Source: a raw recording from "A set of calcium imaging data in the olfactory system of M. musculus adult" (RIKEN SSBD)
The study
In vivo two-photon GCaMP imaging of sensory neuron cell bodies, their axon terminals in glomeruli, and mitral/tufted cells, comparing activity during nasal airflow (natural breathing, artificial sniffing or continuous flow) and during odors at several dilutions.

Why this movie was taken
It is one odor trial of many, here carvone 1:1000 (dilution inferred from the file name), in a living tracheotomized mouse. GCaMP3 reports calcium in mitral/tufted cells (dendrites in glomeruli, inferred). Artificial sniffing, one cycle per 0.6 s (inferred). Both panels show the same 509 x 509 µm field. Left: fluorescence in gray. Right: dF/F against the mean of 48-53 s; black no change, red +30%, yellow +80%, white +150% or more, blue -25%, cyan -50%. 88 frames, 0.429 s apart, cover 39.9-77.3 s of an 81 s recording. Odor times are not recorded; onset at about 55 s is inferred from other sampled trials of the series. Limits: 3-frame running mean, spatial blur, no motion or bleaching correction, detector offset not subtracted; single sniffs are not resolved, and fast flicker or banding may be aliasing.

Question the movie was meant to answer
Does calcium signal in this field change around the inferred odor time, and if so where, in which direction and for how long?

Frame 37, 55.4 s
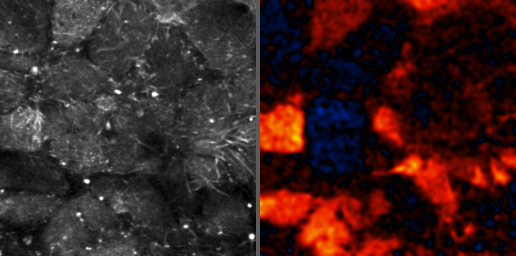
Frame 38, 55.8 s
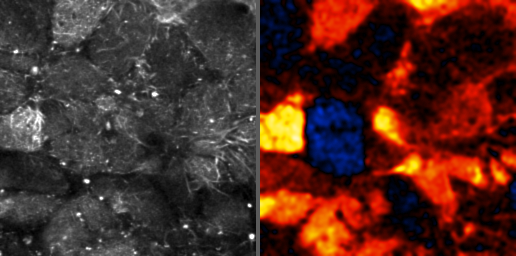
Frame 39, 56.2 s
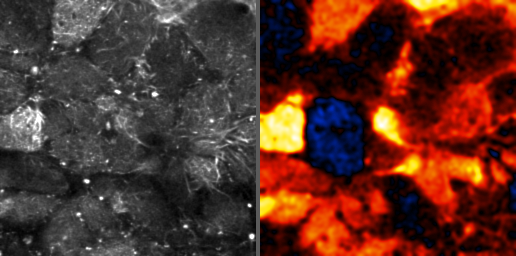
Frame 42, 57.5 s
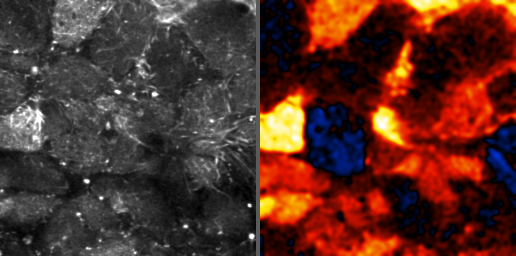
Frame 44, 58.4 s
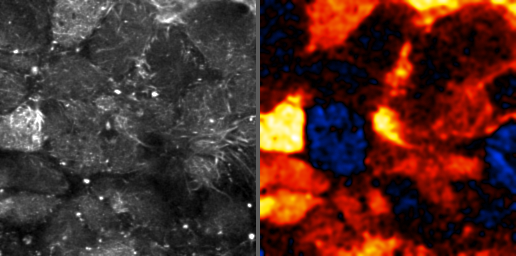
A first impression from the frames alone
Sharply bounded suppression beside the strongest responder for the whole odor response. Seen: the block falls within one step of the neighbour's onset, reaches about -10%, keeps its outline for about 12 s and weakens around the odor end. The dip recurs in the sister recordings (notes). Established: suppressed mitral/tufted calcium usually comes with reduced glutamate in the same glomeruli (PMC8059884). Inference: carvone may remove airflow-driven or spontaneous sensory input, or recruit inhibition. That it fills whole glomeruli with no gradient toward the responder favours glomerulus-specific control over diffusing surround inhibition.

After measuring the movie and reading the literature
Carvone dims one bulb glomerulus beside excited neighbors
In three of three recordings of one field, the smell carvone lowered the calcium signal in one sharply outlined unit of the mouse olfactory bulb by about 12-15% while the smell lasted; whether less sensory input or local inhibition causes this is untested.

What cannot be tested comes first: there is no blank, clean-air, no-airflow or drug trial, and no glutamate or sensory-terminal imaging. The cause of the dip is therefore open.

The olfactory bulb is built of glomeruli, each fed by one receptor type. The first reader saw a block of probably two glomeruli go dim beside a strong carvone responder. The dimming is real, but it belongs reliably to one glomerulus.

Using only frames before the odor, I mapped which pixels fluctuate together. The block splits into a lower glomerulus about 125 um across and a smaller upper one. In three of three recordings the lower one dropped 11-12% at odor onset and regained about 10% at odor end; sham steps stayed within -4.4 to +2.0%. The upper one did not step beyond sham in any recording. The dip is flat inside, with no deepening toward the responder. A census of 529 overlapping patches found the same paired change at this site and at one right-edge spot in all three recordings, against 0, 1 and 0 patches in sham time.

Running mean, blur and color scaling cannot make such a dip, and motion correction leaves it unchanged. Two cautions remain. Fine detail in non-responding regions softened slightly during odor, so haze or a small focus change is possible. One nominally null region rose 7.7% at odor end in one recording.

What is lost? Before odor, the lower glomerulus has a rhythm at 0.68 Hz in all three recordings, about where a 0.6 s sniff would alias. It shrank 27-38% during carvone and recovered. That fits a loss of sniff-locked activity. But the region above lost its weaker rhythm too without a clear change in its mean, and relative to the dimmer signal the loss is only 14-28%. A top glomerulus with the same rhythm is excited. So the rhythm shows there was probably activity to lose, not why it fell.

Reduced excitatory input is my leading reading, at about 50%, because suppressed mitral/tufted calcium often accompanies reduced glutamate. Lateral inhibition stays close behind: it can be sparse and without spatial order, so the flat profile does not decide against it.

The nearest paper I opened, PMC8059884, already describes suppressed mitral/tufted glomeruli. What is left is one more example, in one field and presumably one mouse. The probable source paper could not be read and may plot these trials.

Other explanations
1. Selective lateral inhibition, about 30%. For: neighbors fire at about the same time; mapped lateral inhibition is sparse and spatially unordered up to 1 mm (PMC6367436), so the flat profile does not exclude it; a preprint ties suppression to excitation elsewhere (PMC11908152). Against: no direct test; the adjoining upper glomerulus is not reliably affected.

2. Valve, flow or blank effect, about 10%. Needs blanks, which are not available. Against: other sniff-locked glomeruli rise. For: the aliased rhythm also fell in the region above.

3. Focus change or haze, about 5%. For: null-region contrast fell with odor. Against: added haze would raise signal, not lower it; the adjoining upper glomerulus takes no consistent step; contrast in the lower one did not fall. Depth was not measured directly.

4. Bleaching or run-down as the whole cause, under 5%. It may explain the residual after odor, not the 10% recovery.

5. Processing of the raw data, about 3%. The running mean and blur can smear onset timing and edges but cannot make a 12 s dip; the color baseline of 48-53 s can shift levels, but the step tests use windows next to onset and offset. An unsubtracted offset changes the percentage, not the sign. Scan-line undershoot does not fit. The excerpt hides 0-39.9 s, so the long-term baseline is unknown.

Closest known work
Nearest opened: PMC8059884. Suppressive mitral/tufted calcium in 1.8% of glomerulus-odor pairs in anesthetized mice, often with reduced glutamate. Same: glomerular suppression by odor. Left as new: only this carvone example in one field, with its aliased sniff rhythm.

PMC11908152 (opened): awake mice, suppressed mitral/tufted glomeruli, attributed to interglomerular inhibition. Differs: awake, concentration series.

PMC13116878 (opened): glomerulus-specific basal activity depends partly on airflow. Supports ongoing activity to lose; not odor suppression.

PMC6367436 (opened): sparse, unordered lateral inhibition by optogenetic mapping. Rival mechanism.

PMC7335155 (opened): antagonism between odors in sensory neurons, with inhibitory responses more easily detected in glomeruli. Cites Inagaki et al. 2020, not opened.

PMC6474342 (Economo 2016) and PMC7443284 (Xu 2020): tried, not in the open collection.

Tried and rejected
- Block as one responding unit: rejected.
- Dip unique to this site: rejected; the census also finds a right-edge spot in 3 of 3. A box on the wider right-edge region is biphasic, with a lasting decrease. My first draft said it had no recovery; the spot does recover.
- Rhythm loss as a specific sign of suppression: rejected as stated in my first draft, because the region above also loses it.
- Slow fluctuation loss as a marker: rejected for the same reason.
- Gradient toward the left responder: looked for, not found.
- Lateral motion, duplicate frames, saturation, scan-line undershoot: unlikely as cause.
- Focus: tested by contrast and pattern correlation; not fully excluded. Pattern correlation fell to 0.90-0.94 during odor and stayed near 0.92-0.94 after it, so that part is not odor-locked.

